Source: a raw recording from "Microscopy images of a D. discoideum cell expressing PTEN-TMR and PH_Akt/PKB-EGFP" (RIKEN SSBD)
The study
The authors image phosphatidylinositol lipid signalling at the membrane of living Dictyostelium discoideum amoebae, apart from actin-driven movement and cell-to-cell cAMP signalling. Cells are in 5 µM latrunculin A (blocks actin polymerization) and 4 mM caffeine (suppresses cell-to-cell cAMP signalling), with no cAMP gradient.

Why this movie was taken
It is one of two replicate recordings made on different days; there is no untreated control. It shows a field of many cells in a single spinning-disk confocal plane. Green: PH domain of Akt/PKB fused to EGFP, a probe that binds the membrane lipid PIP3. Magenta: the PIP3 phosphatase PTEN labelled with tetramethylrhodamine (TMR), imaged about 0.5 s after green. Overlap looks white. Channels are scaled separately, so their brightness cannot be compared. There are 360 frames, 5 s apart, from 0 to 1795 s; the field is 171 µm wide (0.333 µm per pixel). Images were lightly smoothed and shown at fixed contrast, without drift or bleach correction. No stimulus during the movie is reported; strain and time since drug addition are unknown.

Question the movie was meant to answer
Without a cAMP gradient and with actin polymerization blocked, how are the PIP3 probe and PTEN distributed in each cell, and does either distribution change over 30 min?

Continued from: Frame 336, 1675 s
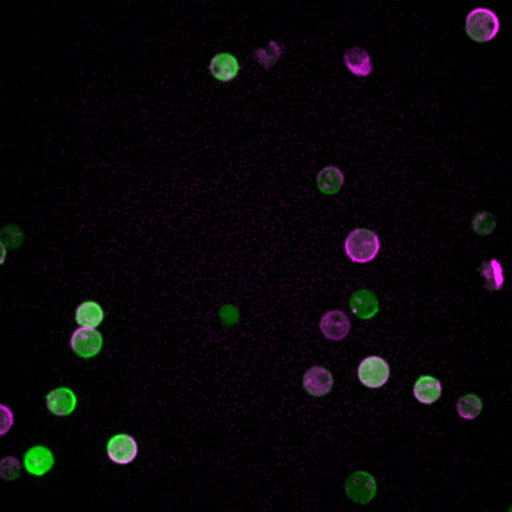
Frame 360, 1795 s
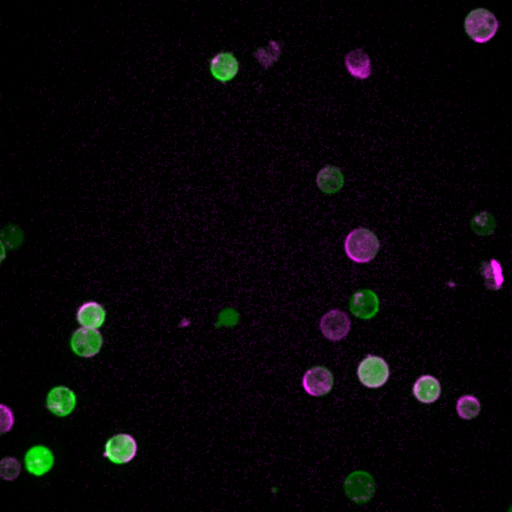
The lipid circuit is still travelling, lapsing and re-forming at the end of the recording, so 30 minutes does not visibly exhaust it. In the touching pair's lower cell, PTEN goes counterclockwise from upper left through the bottom to the right, with PH probe opposite. Counting from about 1590 s, this turn takes about 200 s, its slowest yet, because PTEN pauses at the upper right and again at the bottom; one slow turn cannot establish run-down. The upper cell regains PTEN at its top by 1715 s, so its loss was reversible.

In the bulge-bearing cell, PTEN runs counterclockwise from left through the bottom to the right between 1735 and 1795 s, while a bulge on the left shifts far less, again suggesting exchange rather than rolling. The upper-right corner cell holds PTEN on its left until about 1770 s, then turns the same way to the bottom. The cell at the close-up's lower left, whose crescent faded by 610 s and returned only briefly since, gains a strong left-sided crescent from about 1700 s, so a long-quiet membrane can still polarize.

Actin assembly therefore seems dispensable for these domains, although the movie has no untreated control. Caffeine makes cAMP relay an unlikely driver, but it also raises excitability itself: latrunculin-treated cells seldom show sustained waves without it (PMC10933043).

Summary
Each amoeba runs a lipid circuit on its plasma membrane in which PIP3 and PTEN tend to occupy opposite arcs. From other work, PI3-kinase makes PIP3, PTEN removes it, the two exclude each other, and excitable Ras upstream drives the waves (PMC6432713, PMC10933043). Several cells were already polarized at 0 s, and domains had moved by 40 s in cells that stayed round. Domains circled, reversed (250-300 s), paused, vanished and re-formed. In the touching pair, the lower cell turned counterclockwise from about 250 s to the end, taking about 120 s per turn until 540 s, then mostly 140-170 s, with a last turn near 200 s. The upper cell changed direction: counterclockwise at first, clockwise from 250 s, counterclockwise again at about 475-640 s, and clockwise for most of 730-1100 s, with turns of about 70-100 s before it became irregular. The largest PTEN-rich cell moved unevenly and more slowly. The smallest cell repeatedly lost and regained its PTEN arc, and other cells stayed nearly uniform for long periods. Waves still ran at 1795 s. Domains leaving the single plane could mimic some losses.

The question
The movie answers this partly. In polarized cells PTEN forms a crescent with the PH probe enriched opposite; other cells carry PTEN around most of the rim or keep the PH probe largely cytosolic (0 s). Both distributions change: the touching pair, the upper-right cell and the largest PTEN-rich cell have differently placed arcs at 0, 235, 645, 960 and 1795 s, and the frames between show continuous travel (for example 270-300 s and 795-825 s). PTEN-TMR dims somewhat in many cells, perhaps by bleaching, but waves show no general run-down. So domains form and move with latrunculin and caffeine present. Without an untreated control or a check of drug action, the movie cannot show how actin or cAMP relay modifies them. Caffeine is not neutral either, since in other work it turns occasional excitation into continuous waves (PMC10933043). In the isolated cell below the pair, the internal pattern hardly turned while its arcs travelled (195-445 s), which argues against in-plane rolling there. Rolling elsewhere and out-of-plane movement are not fully excluded.

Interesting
Touching cells keep separate periods and independent directions: opposite at 300-460 s, the same at 475-640 s, mostly opposite again later. Contact apparently neither synchronizes the circuits nor sets their sense. I am fairly confident for this one pair; volumetric imaging of many pairs, with phase analysis, would test it.

Cells differ in excitability. The smallest cell alternates between active and quiet, and the lower-left close-up cell loses its crescent by 610 s, regains weak ones and forms a strong one only after 1700 s. A cell with hardly detectable PTEN-TMR at the field's bottom carries its PH arc clockwise for most of 260-1330 s, at roughly 250-300 s per turn; unlabelled PTEN probably acts there. Probably the balance of Ras, PI3-kinase and PTEN activity sets threshold and period. The differences are clear, the cause is a guess. Graded PI3-kinase inhibition, or measuring period against PTEN level, would test it, with lower illumination to check for light damage.

PTEN-labelled bulges appear and vanish despite latrunculin (175-235, 1375-1450 s). They may be blebs where membrane detaches from a weakened cortex, and lipid state might bias their site. I am moderately sure they are blebs, unsure of any link. Imaging a membrane dye and a cortex marker while changing osmolarity would help.

